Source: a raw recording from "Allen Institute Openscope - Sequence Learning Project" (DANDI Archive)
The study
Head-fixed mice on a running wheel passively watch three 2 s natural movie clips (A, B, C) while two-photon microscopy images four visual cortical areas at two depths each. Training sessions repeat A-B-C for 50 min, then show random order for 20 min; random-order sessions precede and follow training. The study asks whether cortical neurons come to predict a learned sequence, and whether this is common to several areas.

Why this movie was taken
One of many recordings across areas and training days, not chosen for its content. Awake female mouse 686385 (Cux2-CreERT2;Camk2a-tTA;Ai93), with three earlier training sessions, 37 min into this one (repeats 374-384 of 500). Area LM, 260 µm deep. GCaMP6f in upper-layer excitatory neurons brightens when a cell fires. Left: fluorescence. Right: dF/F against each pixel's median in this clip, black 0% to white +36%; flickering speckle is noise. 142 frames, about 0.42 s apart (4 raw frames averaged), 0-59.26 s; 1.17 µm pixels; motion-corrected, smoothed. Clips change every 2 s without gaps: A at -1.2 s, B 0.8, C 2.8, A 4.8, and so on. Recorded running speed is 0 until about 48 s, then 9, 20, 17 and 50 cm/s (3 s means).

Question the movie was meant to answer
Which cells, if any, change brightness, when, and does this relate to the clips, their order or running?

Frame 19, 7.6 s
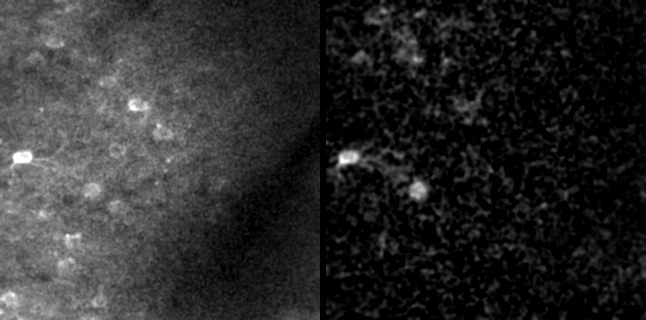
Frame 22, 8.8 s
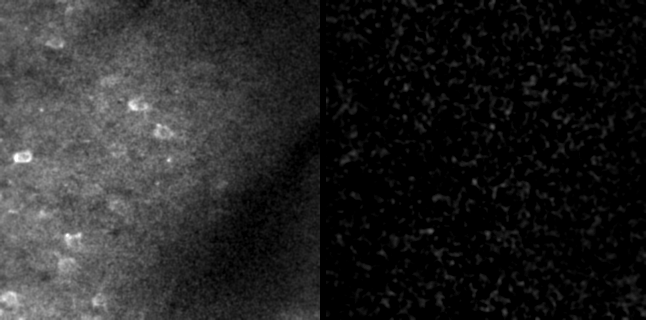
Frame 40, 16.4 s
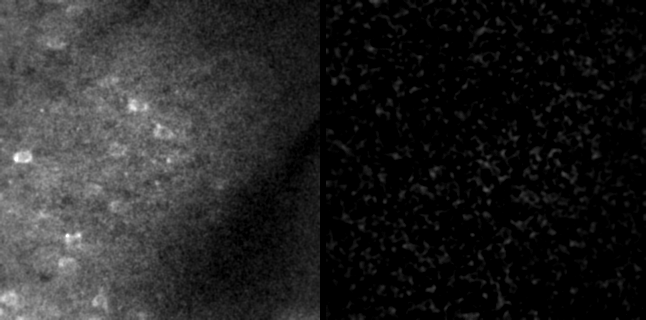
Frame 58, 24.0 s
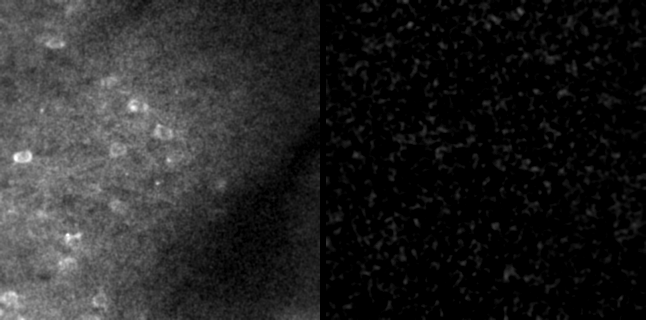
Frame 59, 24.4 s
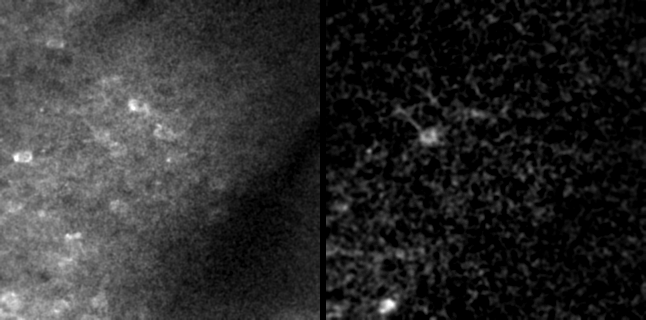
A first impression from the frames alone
Neuropil answers every resting B clip although the active somata change. The diffuse signal rose about 1-3% roughly 0.8 s into all eight resting B clips, weakly in some. The somata firing with it differed from cycle to cycle and included the round, edge, lower-border and B-candidate cells. One reading is that a reliable volley reaches LM, perhaps through axons from V1 or thalamus, and only a shifting few local neurons convert it to spikes. The labelled processes could also belong to local, out-of-plane cells. The same rise in all five B clips of an earlier random-order session argues that it does not need the trained order. The roughly 0.8 s delay suggests a feature inside B, though indicator rise time and frame averaging add to it.

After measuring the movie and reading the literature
Diffuse glow rises mid-clip B, partly screen light
In one resting mouse the diffuse glow between brain cells rose about 1% in seven of eight showings of one film clip; some of this is probably stray screen light, the rest looks like ordinary visual activity, and the averaged cell bodies were about as consistent as the glow.

Missing tests first: no laser-off frames, monitor trace, pupil or soma-targeted indicator, and only eight resting B clips. The source of light and of the neuropil signal is therefore inferred.

Between the cell bodies of this LM field, the diffuse glow rises during clip B in 7 of 8 resting repeats, by about 1% on average, peaking near 1 s (p = 0.0008). "Every B" is too strong: one gave nothing and three were weak.

The dark vessel shadow rises too, by 27% of the lit change (4-44%). In three other mice the B rise is equally large in dark and lit regions, and their additive time courses agree (r = 0.80-0.96). This movie's shadow follows that course even with the tissue signal removed (partial r = 0.77). I infer that monitor light reaches the detector. The 27% is an upper bound, since running also raised the shadow (ratio 0.34), presumably through scattered fluorescence.

Light is not the whole story. The rise grows with tissue brightness (1.8 +/- 0.6%; p = 0.002), and survives shadow subtraction and removal of active pixels in 7/8 B, against 0/7 A and 3/8 C above 5 units. It recurs in 5/5 B of the same mouse's random-order block, so the trained order is not needed at the time, though that block followed training. It was not detected in this mouse's first session or in three other mice. Against my separation, the shadow-subtracted signal still resembles the light profile (r = 0.68); clip brightness driving neurons would do the same. Lateral motion is excluded; a small z-shift is not.

Averaging four raw frames, smoothing and fixed contrast could not create a B-locked rise, but they blur its delay; stray light could add to it, and an eight-clip excerpt limits any claim about reliability.

The leading somata do change. A dependable volley with undependable conversion is not established: averaged somata gave mean/SD 1.05-1.56 for means over three sets, 0.9-1.2 for medians and z-averages, and neuropil 1.1-1.2. Neither is shown to be steadier. Neuropil and soma means did not covary over the eight B clips (r = -0.20), which leaves the volley possible.

The nearest opened paper, PMC5519560, already shows visually driven V1 neuropil steadier than neighbouring cells, with both readings discussed. What remains new is area LM and a natural clip, in one mouse. I commit to ordinary visually evoked neuropil plus stray light, about 75% likely.

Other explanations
1. All screen light: under 5%. The focal rise grows with baseline brightness, 5 to about 25 units; light in other mice is flat.
2. No light, shadow only carrying scattered fluorescence: about 7%. For: running ratio 0.34 resembles B ratio 0.27. Against: partial correlation 0.77 with the other mice's light profile.
3. Reliable V1 or thalamic volley that few local cells convert (first reader): about 8%. For: leading somata change; the single soma is typically unsteady (median mean/SD 0.36). Against: a soma average is about as steady: 1.45 (112 mixed ROIs), 1.56 (19 hand-picked), 1.28 (15 chosen mainly from the mean image) or 1.05 without the strongest cell; neuropil 1.1-1.2; 15 soma-sized neuropil patches 0.88 (0.51-1.42). Median or z-averaged somata give 0.9-1.04. With 8 trials no difference is resolved either way (bootstrap -5.4 to +1.0). Trial-by-trial neuropil and soma means did not covary in B (r = -0.20, n = 8), which leaves this rival open. Thalamic axons should not be labelled in this Cux2 line (established); V1 upper-layer axons could be.
4. Z-shift: about 5%.
5. Arousal, pupil or chance: about 10%; pupil not available.
6. Learned prediction: under 3%; 5/5 B in random order, though after training.

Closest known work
PMC5519560 (opened at selected passages): nearest. L2/3 of mouse V1, OGB and GCaMP6s, gratings. Neuropil patches are visually driven, with Fano factors 5-20 times smaller than neighbouring cells; it already discusses pooled activity versus input from other areas from which cells sub-select. Same: visually locked diffuse neuropil beside variable somata. Differs: V1 not LM, gratings not a natural clip. Left as new: only the area and stimulus, in one mouse.
PMC8397750 (opened at selected passages): V1 L2/3 cells answer repeated natural clips in sparse, stochastic episodes at fixed times; somata only, neuropil subtracted.
PMC10849505 (not opened; abstract): V1 sequence learning; the abstract does not treat neuropil.

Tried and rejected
Run: shadow subtraction, regression on baseline, random-time permutation, five windows, motion and fine-structure checks, mask without active pixels, three soma sets, matched neuropil patches, cross-mouse light profile with partial correlation, running as positive control. My 19-soma set was partly chosen by activity, which favours somata, so I repeated it with 15 chosen mainly from the mean image; two of the 15, (92,189) and (218,184), are faint and were also known to be active. The first patch-number match failed (77 of 112 needed). Single neuropil patches gave median mean/SD 0.70, or 0.39 after shadow subtraction, against 0.32-0.36 for single ROIs, so small patches are hardly steadier once light is removed. I withdraw a fixed 30% light share: the shadow gives an upper bound only. Not possible here: laser-off frames, monitor luminance, pupil, all 500 repeats, soma- or axon-targeted indicator, a pre-training random block of this mouse. A search for published screen-light artefacts found nothing close.

